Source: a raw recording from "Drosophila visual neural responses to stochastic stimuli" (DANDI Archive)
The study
The authors image neurons of the motion-detection circuit in the optic lobe of living Drosophila by two-photon microscopy while the flies view visual stimuli. They alter ion channel expression in single cell types to ask how the timing of excitatory and inhibitory inputs bears on the speed tuning of the direction-selective cells T4 (light edges) and T5 (dark edges).

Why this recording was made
It is one of many; by its label (T4T5_GC6f_Mi1) it is a genetic control, a female with the Mi1 driver but no manipulation. T4 and T5 express GCaMP6f, brighter when calcium rises. Left: fluorescence, fixed contrast. Right: dF/F against each pixel's 25th percentile in this clip, from -54.5% (black) to +306.5% (white), dim pixels damped. The clip covers 0 to 59.69 s, the first 780 of 12762 raw frames, 4 averaged per movie frame (195 frames), timed at the stated 13 Hz (the series header says 3 Hz, taken as an error). Stimulus content and times, and scale, are not recorded. Frames appear already motion-corrected; 44 raw frames shifted by over 8 px were moved back, so black margins and jumps may remain. Bleaching is uncorrected; stripes or uniform flicker are probably stray stimulus light. The view may be rotated or mirrored. Nobody chose the clip for its content.

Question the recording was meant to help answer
How do T4 and T5 neurons respond to visual stimuli in a control fly, for comparison with flies whose input neurons are manipulated?

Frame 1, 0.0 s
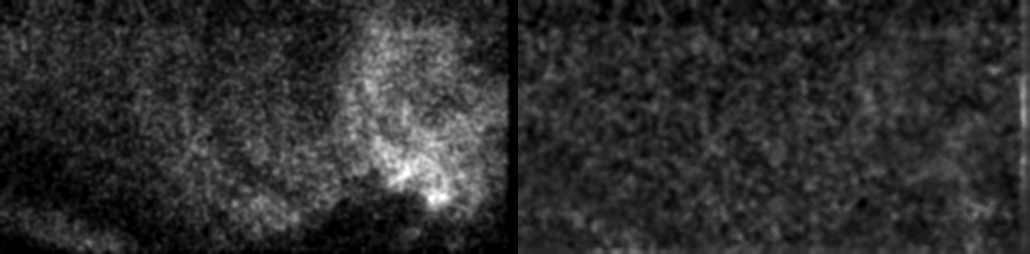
T4 and T5 are the first direction-selective cells in the fly's ON and OFF motion pathways. From other work, T4 dendrites in medulla layer 10 compare excitation from Mi1 and Tm3 with slower or spatially offset input, including inhibition from Mi4, C3 and CT1. T5 makes a similar comparison for dark edges in lobula layer 1, with input from Tm1, Tm2, Tm4, Tm9 and CT1. Both send axons to the lobula plate, where four layers each carry one preferred direction. Relative input timing should help set which speeds drive calcium best. Mi1 is unmanipulated in this fly, so it supplies the normal responses for comparison.

At this moment the population sits near its resting calcium level: dF/F is an even, low grain with no coherent patch, column or layer active. The GCaMP6f fluorescence instead mostly maps where labelled neurites are dense. The brightest, mottled neuropil is probably lobula plate packed with T4/T5 terminals, and the dimmer broad band beside it may be dendritic neuropil or another part of the arbors; the frame cannot settle which. The brightest clumps at its margin are not raised in dF/F, so they probably reflect dense labelling or steady basal calcium rather than a response. Individual neurons are not resolved.

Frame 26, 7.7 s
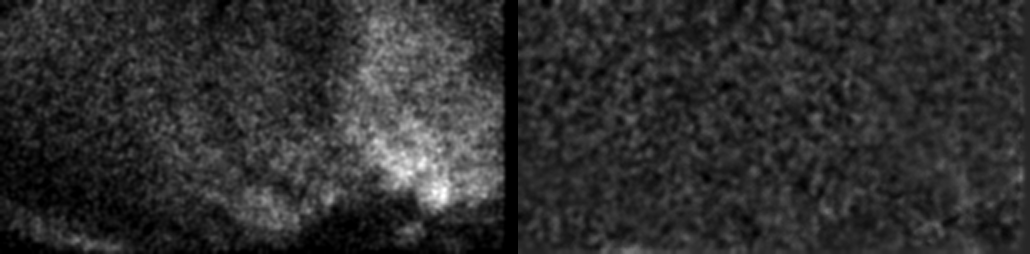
T4 and T5 stay near resting calcium for most of these 7.7 s, after one weak, brief rise at the start. Between about 0.6 and 1.5 s, dF/F lifts by about a quarter in the arc of dimmer neuropil next to the probable lobula plate and by less in the outer arc and the plate. It is broad, has no clear path, and fades by about 2 s. It could be the end of a response that began before the clip, or slight refocusing.

At about 2.5 s, small dF/F spots appear along the plate's lower margin, but its bright clumps change position and shape at the same moment and the spots are gone or rearranged by the next views. That fits brief brain movement sliding densely labelled neurites across a steep edge better than terminals firing.

In other work, T4 and T5 respond weakly to stationary scenes, because their inputs must arrive in the right sequence to drive them. The signal from tissue-free areas, probably stray stimulus light, is low and steady here, so the screen was probably dark and unchanging.

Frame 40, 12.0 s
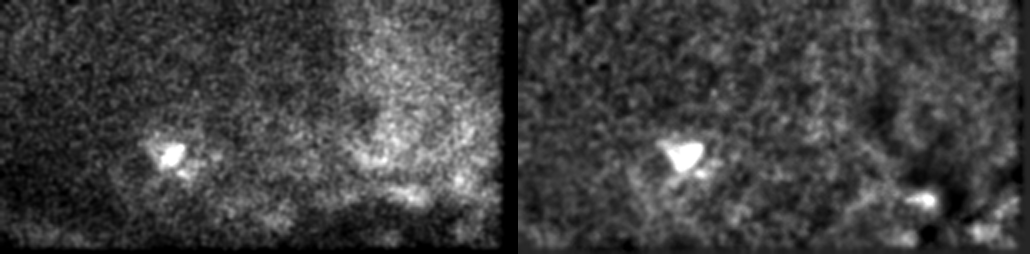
T4 and T5 arbors begin a strong response, probably to a light edge entering the view. From about 9 s the signal rises evenly even where there is no labelled tissue, as expected of stray light from a brightening screen. As it starts, a small patch at the far end of the outer arc of the dimmer band brightens by about a third (9.5 to 10.5 s) and fades. At 11.4 to 11.7 s two patches appear together near the other end, one on each arc, the inner one up about 40%. By 12.0 s the outer one is a compact patch well above twice its baseline, while the inner one weakens.

Three other control flies, whose background brightens at the same time, also light up here, so these patches are probably calcium driven by the stimulus. An edge crossing a few receptive fields would recruit just such a small set of neighbouring columns.

The brain also moves from 11.7 s: the probable lobula plate loses its bright clumps and its lower margin is redrawn, with bright and dark dF/F side by side. Those margin spots are probably displaced terminals, not activity.

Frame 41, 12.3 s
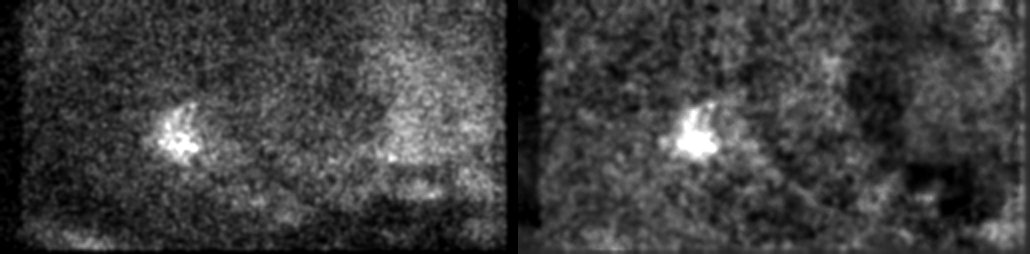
The responding group of T4 or T5 arbors in the dimmer band holds high calcium and spreads to neighbours. The compact patch becomes a larger, mottled clump with two or three fine prongs, most of them toward the far end of the band. Calcium entering neighbouring arbors as an edge advances over their receptive fields would enlarge it this way. The persistence over 0.3 s is no surprise, because GCaMP6f decays over a similar or longer time.

The brain is still displaced, and a small depth change may alter the clump's outline. It is unlikely to create the signal, since the rise began just as the screen apparently brightened and other control flies respond at the same moment.

The probable lobula plate keeps a shifted border, with dF/F below baseline along it and near its lower margin, as expected where densely labelled terminals have moved away and dimmer tissue replaced them. Its interior shows no coherent rise, so no T4/T5 output layer is visibly responding, although displaced terminals could hide a weak one.

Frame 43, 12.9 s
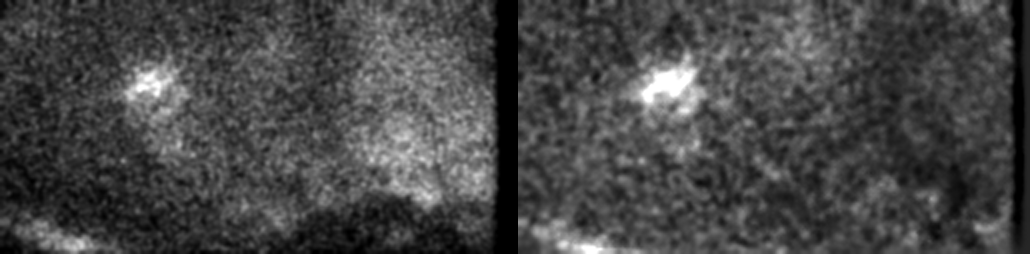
Successive groups of T4 or T5 arbors now respond in turn along the dimmer band. Between 12.3 and 12.6 s the earlier clump dims to a faint remnant, while a broken, loop-like cluster lights up beside it, farther along. By 12.9 s the new site is a compact patch near the top of the dF/F scale, with only a weak trail behind it. A fainter patch, up nearly 30%, has appeared level with it on the inner arc, nearer the probable lobula plate.

Because these neurons are retinotopic, an edge crossing neighbouring receptive fields would recruit adjacent arbors this way, with GCaMP6f's slow decay leaving the trail. A companion on the second arc is what two maps of the same visual field would show. The view is still displaced and slides sideways at the end, but other control flies show a sweep along their arbors at the same time, so depth drift through an oblique bundle is now an unlikely explanation.

The below-baseline zones around the lobula plate shrink as its margin recovers. The plate shows no coherent rise.

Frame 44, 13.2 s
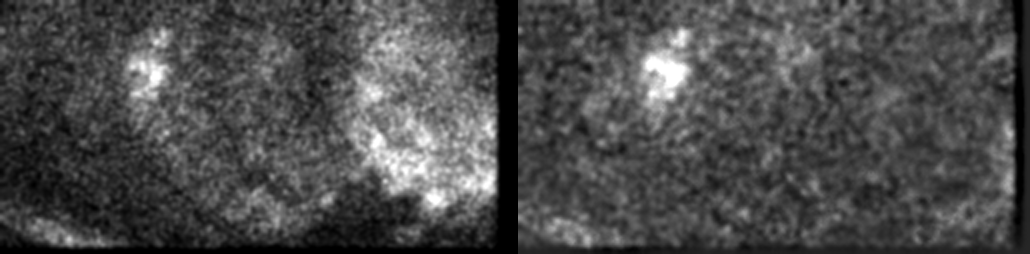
The T4 or T5 response continues along the dimmer band while the brain settles back near its resting position, which makes movement an unlikely cause. The probable lobula plate has its bright clumps and clear margin again, and the raised signal at the far lower tissue edge fades, as expected for movement. The patch in the band stays near the top of the dF/F scale, where the band was at baseline before. Its trailing side dims and a small extension lights up ahead, and the fainter patch on the inner arc, now up about 40%, keeps pace.

That is recruitment of neighbouring retinotopic columns, probably by the light edge whose stray light has been raising the background since about 9 s. Two arcs responding side by side could be T4 dendrites in the medulla and T5 dendrites in the lobula, or arbors at different depths of one map; this frame cannot tell.

The plate is about 20% above baseline after allowing for stray light. That could be terminals starting to respond, but terminals coming back into focus would do the same, and no compact matching spot appears among them.

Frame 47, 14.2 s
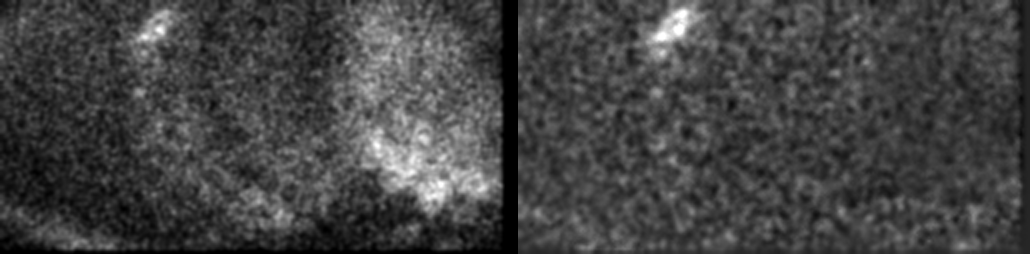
The wave of T4 or T5 activity reaches the far end of the dimmer band and begins to relax. By 13.5 s the earlier site has nearly returned to baseline while an elongated patch farther along exceeds 300% dF/F, with a weaker companion on the inner arc. The patch holds its slanted shape at 13.8 s, then weakens by 14.2 s, breaking into two brighter spots. Since about 12.0 s the response has travelled steadily one way, as expected when a single edge crosses neighbouring receptive fields.

The lobula plate keeps its main clumps and margin, so this decline is calcium clearing rather than movement. Losing about a quarter of the signal in 0.3 s is compatible with the indicator, since calcium leaves GCaMP6-type sensors at roughly 1 to 5 per second (PMC5138832). The edge has probably passed these receptive fields, or the wave runs on beyond the nearby edge of view.

The plate interior also brightens broadly, by about a quarter at 13.5 s, and is almost back by 14.2 s. Terminals passing on the same motion signal would do this, but so would focus settling after the movement.

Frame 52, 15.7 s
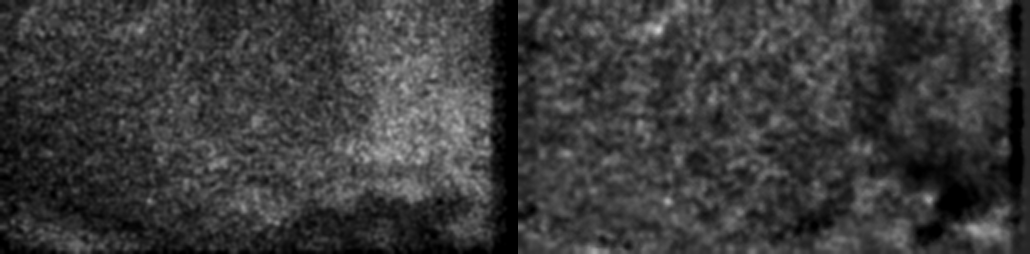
The active group of T4 or T5 arbors returns most of the way to resting calcium. The patch in the dimmer band loses most of its dF/F by 14.5 to 14.8 s, while the probable lobula plate keeps its bright clumps and margin, so this part of the decline is probably calcium being cleared and GCaMP6f releasing it after drive ended. A thin streak brightens slightly at the same site at 15.1 s, perhaps weak renewed activity, but the tissue begins to shift then. By 15.7 s only a faint spot remains.

From 15.1 s the brain moves again: the lobula plate's clumps smear and then vanish, probably through a depth change. The deep below-baseline dF/F at its lower margin therefore reflects densely labelled terminals leaving the plane, not inhibition of T4/T5, and the bright flecks beside it are displaced tissue. This second disturbance lights no new patch in the dimmer band, which modestly favours calcium for the earlier event, though the two displacements may differ.

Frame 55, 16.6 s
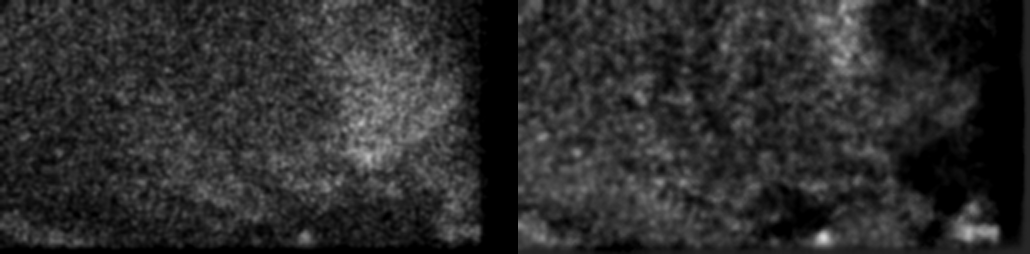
T4 and T5 show no calcium response that I can separate from a large brain movement, which continues through this interval. At 16.0 s the probable lobula plate appears as a smaller, rounded mass ringed by below-baseline dF/F, and its usual clumps are missing. Labelled terminals have therefore probably left the focal plane, giving a cross-section at another depth.

By 16.3 to 16.6 s this neuropil slides toward the dimmer band. dF/F rises where its leading flank covers formerly dim tissue and falls deeply on the side it vacates. That opposed pair is what displacement predicts; a T4/T5 output layer responding would brighten within the neuropil, whose interior stays near or below baseline. A compact spot appearing at the lower tissue edge at 16.6 s is probably a cell body or neurite brought into view.

The last faint spot in the dimmer band is gone by 16.0 s, but the shift prevents reading that as calcium decay. Muscle contraction or fly struggling may be moving the brain; the frames cannot show which.

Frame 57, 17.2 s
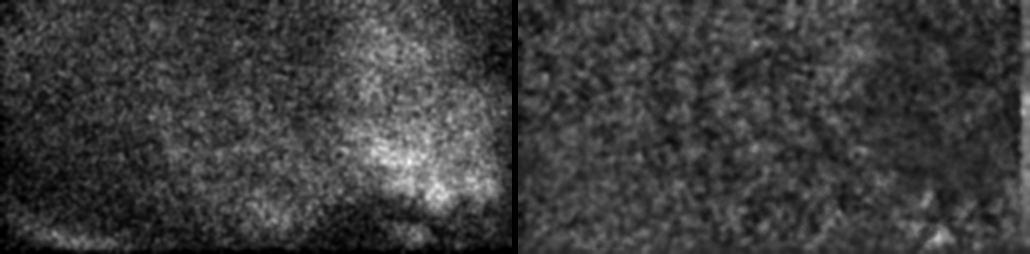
T4 and T5 are back near resting calcium once the brain settles, so the large dF/F changes during this movement left no lasting response. At 16.9 s the probable lobula plate regains its lower margin and some of its bright clumps but still lies toward the dimmer band. Focal depth therefore probably recovered before lateral position. The bright dF/F strips at that moment follow displaced neuropil edges, with dark zones on the vacated side, and nearly all disappear by 17.2 s as the tissue slides back. Calcium in an active output layer would not be expected to cancel so neatly with position.

With the anatomy restored, the dimmer band is flat where the earlier patch was, supporting a transient calcium rise there that has since decayed. The spot at the lower tissue edge shifts along with the margin clumps from 16.9 to 17.2 s, so it is probably a fixed labelled structure. The one at 16.6 s may have been this same structure displaced, rather than one newly brought into focus. Small residual flecks remain there, probably from imperfect realignment.

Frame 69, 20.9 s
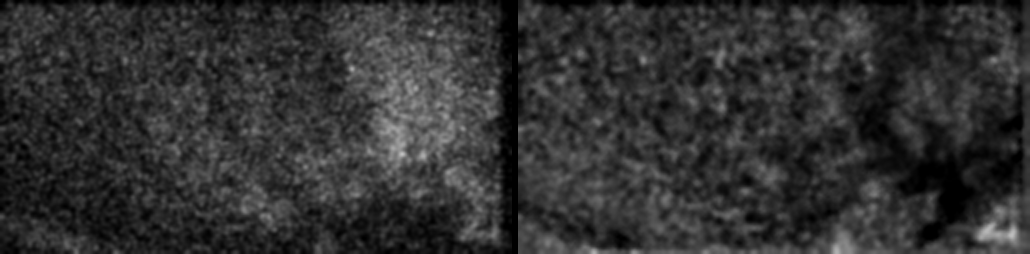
T4 and T5 stay near resting calcium from 17.8 to 20.3 s, with the anatomy fairly stable and no lasting dF/F rise in the dimmer band or the probable lobula plate. The plate's clumps are sharpest and brightest at 17.8 s and vary afterwards without a steady rise, which fits small focus changes better than terminals being driven. Any stimulus on screen therefore produced no visible sustained response in this plane, though a brief one could have been missed.

The small spot outside the plate's margin stays there through 20.3 s, and its dF/F looks ring-like at 19.7 s. It may be a T4/T5 cell body, since these somata lie in the rind beside the lobula plate, but slight displacement could also draw such a rim.

By 20.9 s the brain has moved again, probably in depth: the clumps vanish and the margin falls deeply below baseline as labelled terminals leave the plane. The dimmer band again shows no compact patch, modestly favouring calcium for the earlier event.

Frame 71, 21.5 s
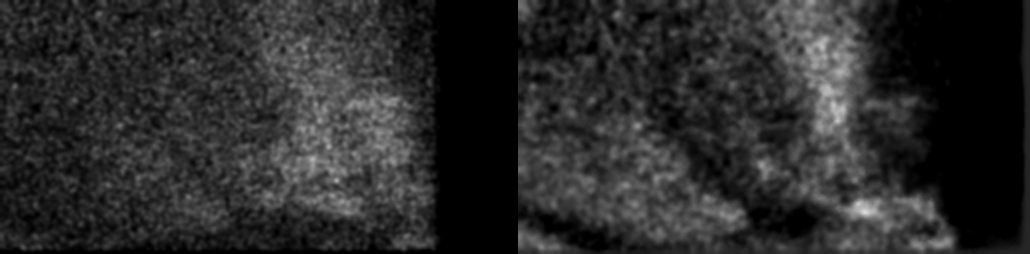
T4 and T5 show no calcium response that I can separate from displacement, which now becomes the largest so far. At 21.2 s the probable lobula plate is a blurred mass without its clumps, as expected if its terminals are still out of focus. By 21.5 s some internal texture and a lower border reappear, so the plane has perhaps partly recovered, but the whole neuropil lies far toward the dimmer band.

The bright dF/F strip follows its leading flank, where dense T4/T5 neurites cover normally dim tissue, while the vacated side falls below baseline. An active output layer would instead brighten within the neuropil. The slide is roughly as wide as the new empty margin, so motion correction misled by a depth change may have created much of it; true sideways brain movement could be smaller.

The broad haze along the dimmer band also fits shifted tissue better than a few columns responding. No compact patch like the earlier one appears, though a weak response could be hidden.

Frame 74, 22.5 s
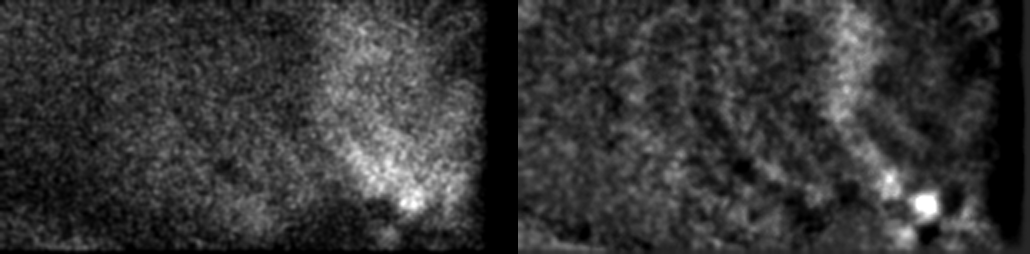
T4 and T5 remain without a response I can separate from movement while the brain returns toward its resting position. The probable lobula plate stays blurred and displaced through 21.8 s, then slides partway back, and its bright margin clumps return only at 22.5 s. Focus therefore recovered mostly in this last step, later than I suggested at 21.5 s.

The compact spot that saturates dF/F at the plate's lower tip coincides with one of these returning clumps and has dark zones beside it. It is probably densely labelled terminals lying over normally dim tissue, because the plate is still offset toward the dimmer band. Local calcium entry could add to it; a signal that outlasts the return to rest would support that.

The bright dF/F strip still follows the plate's leading flank, while the interior shows no matching rise. The haze in the dimmer band flattens as the offset shrinks, as expected of shifted tissue, and no group of columns lights up there.

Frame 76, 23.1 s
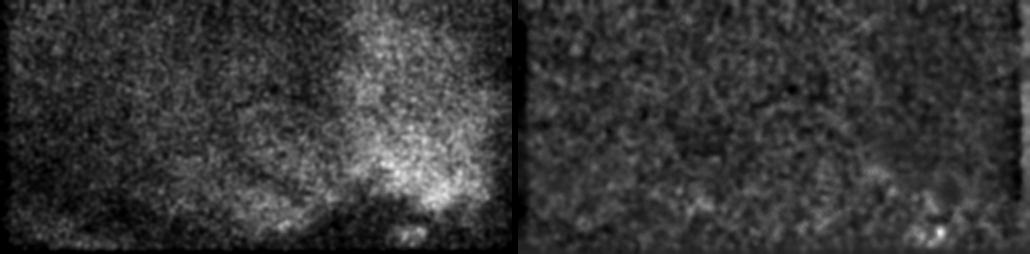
T4 and T5 are again near resting calcium across the visible tissue, so this second large displacement also left no lasting response. At 22.8 s the probable lobula plate is still offset, with the bright dF/F strip along its leading flank and the saturated spot at its lower tip. By 23.1 s the plate slides home and both disappear, although the clump that coincided with the spot still fluoresces brightly. I had said a signal outlasting the return would support calcium entry. This one does not, and falling from the top of the scale to near baseline in about 0.3 s is probably too fast for GCaMP6f alone.

The small body outside the margin sharpens between 22.5 and 22.8 s, so refocusing continued slightly past 22.5 s. It then moves with the plate, as an attached labelled structure such as a soma would, leaving only small flecks probably due to imperfect realignment. The dimmer band is flat, with no group of columns active.

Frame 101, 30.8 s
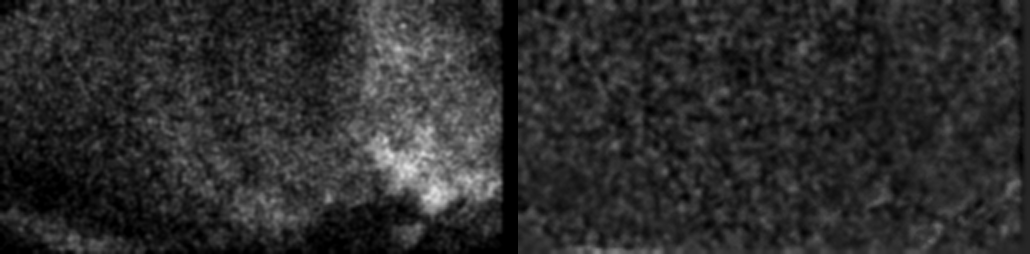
T4 or T5 arbors respond early in this interval, probably to a dark edge, and then rest. The background light falls between about 22 and 26 s. As it falls, a compact spot brightens at 23.4 s on the inner arc of the dimmer band, close to the probable lobula plate; by 23.7 s it is larger and up almost 90%. By 24.3 to 24.6 s the activity has spread up the inner arc to the plate's near border, and at 24.9 to 25.8 s a weak patch lights the far end of the band. This is the same direction of travel as the wave at 12 to 14 s. Other control flies respond at this moment too.

The main signal lies on the inner arc, whereas the earlier wave, during brightening, was strongest on the outer one. The inner arc may therefore hold T5 dendrites in the lobula and the outer one T4 dendrites in the medulla.

The plate itself rises by about a third at 24.6 s. Its terminals may be carrying this response, although the clumps are also unusually sharp.

At 25.5 and 29.5 s the lower margin takes nearly the same displaced arrangement, probably recurring brain movement. By 30.8 s everything is flat.

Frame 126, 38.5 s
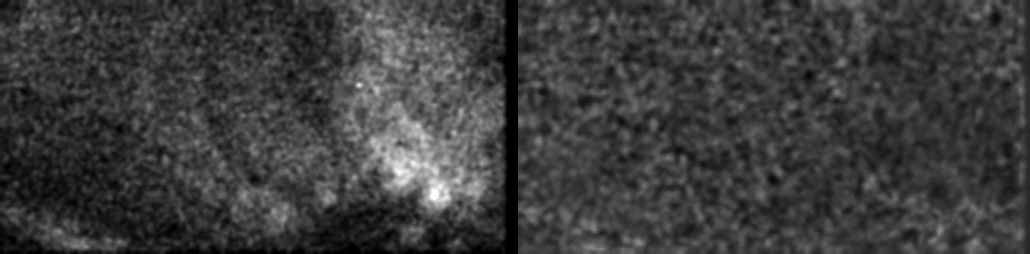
A wave of T4 or T5 activity runs back along the dimmer band, opposite to the one at 12 to 14 s. It starts at the end far from the lower tissue edge at 32.9 s, passes the middle of the band at 33.5 to 33.8 s, where single spots rise by about 90%, reaches the lower part at 34.5 to 34.8 s and ends beside the probable lobula plate at 35.1 s. By 35.4 s it has gone. A weaker patch runs level with it on the inner arc.

The background light starts to rise at about 33 s, and other control flies show the same reversed sweep now, so a light edge moving the opposite way is the likely cause. Because the map is retinotopic, reversing the edge reverses the order in which arbors are recruited. Different T4 subtypes probably answer the two directions.

The plate keeps its anatomy and stays within a few per cent of baseline. This wave is about a third as strong as the first, perhaps because fewer cells tuned to this direction lie in the plane.

The later, even haze over the band matches the raised background and is probably stray light. Flecks at the plate's margin at 37.2 s fit small displacement.

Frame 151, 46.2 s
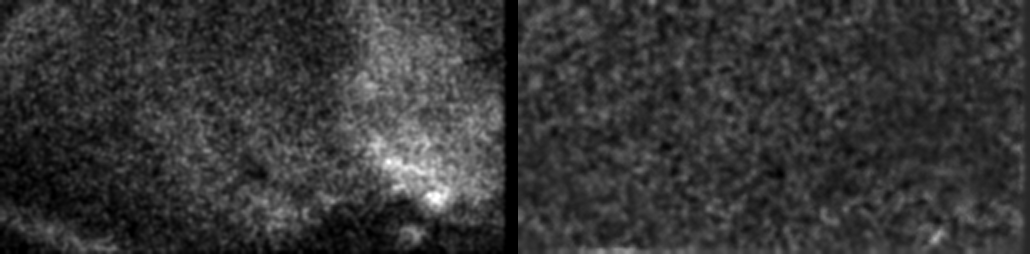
T4 and T5 stay near resting calcium for most of this interval, while the brain moves in and out of a displaced pose. The background light stays high and steady to about 44 s, so the screen was probably bright and unchanging, which would give these motion detectors little drive.

At 40.9, 42.5 and 44.9 s the probable lobula plate's lower margin shows similar bright spots separated by a dark gap, and its terminal clumps spread into a flatter row. The plate's interior dims slightly, as expected if dense terminals leave focus. The pattern resembles those at 25.5 and 29.5 s, favouring recurrent movement, though local calcium in margin neurites cannot be excluded.

From about 44.9 to 45.8 s a weak patch, up by roughly a quarter, appears at the far end of the dimmer band as the background begins to fall. Displacement clouds its start, but it remains once the plate has settled, so a few arbors are probably beginning to respond to a dark edge. Other control flies also begin to respond about now. By 46.2 s that site is at baseline and the main clump is compact again.

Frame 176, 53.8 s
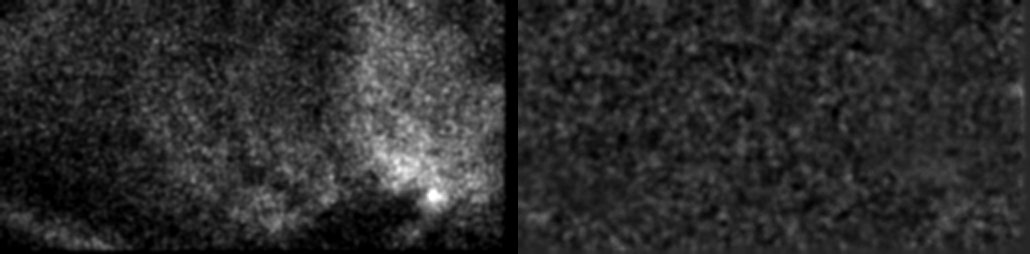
T4 or T5 arbors respond in sequence at the start of this interval, then rest. At 46.5 s two small patches appear level with each other on the outer and inner arcs of the dimmer band. By 46.8 s the activity lies farther down the inner arc, at 47.1 s it peaks beside the probable lobula plate, with a spot there above 150% dF/F, and by 48.6 s it has faded. The wave runs toward the plate, the same way as the one at 33 to 35 s.

The background light is falling now, so a dark edge is the likely stimulus, and other control flies respond at nearly the same time. As in the response at 23 to 25 s, the strongest signal is on the inner arc, again suggesting T5 dendrites there. The plate's clumps keep their arrangement through 47.1 s and shift only slightly at 47.4 s, so a depth change does not explain the sequence. The plate itself stays within a few per cent of baseline.

At 51.4 s the clumps spread into a row and the possible soma outside the margin brightens, much like the earlier displaced pose. The lower dF/F across the band after 49 s matches the lower background light more than bleaching.

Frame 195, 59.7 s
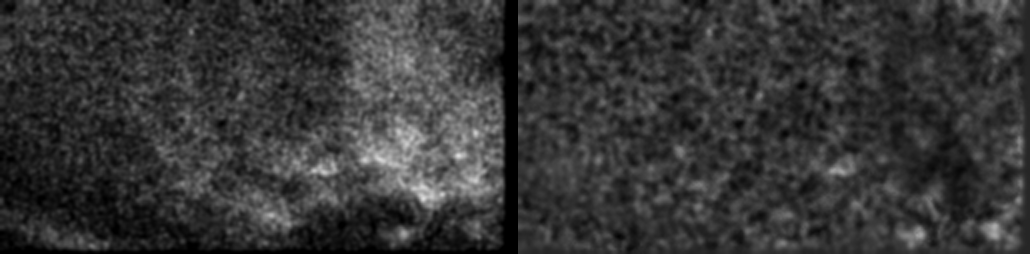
T4 and T5 stay near resting calcium from 53.8 to about 59 s: no layer of the probable lobula plate and no group of columns in the dimmer band shows a lasting dF/F rise. The background light is low until about 57 s, so the screen was probably dark and unchanging. The plate's main margin clump weakens at 55.7 and 57.8 s but is compact again at 56.6 and 58.8 s, which fits small focus changes; the margin is most disturbed at 57.5 s, as in earlier displaced poses.

From about 57 s the background rises again, as it did from about 9 and 33 s. At 59.7 s a short bright neurite appears on the inner arc where the dimmer band approaches the plate, with dF/F up about 30%. Activity began at this same place at 11.4 s, so this may be the start of another response to a light edge. The clip ends before any spread could show it.

The brain also takes its displaced pose at 59.7 s: the clump spreads and dims, the plate's lower interior falls below baseline, and spots appear at the possible soma and along the outer margin. A depth shift could therefore also produce the neurite signal.

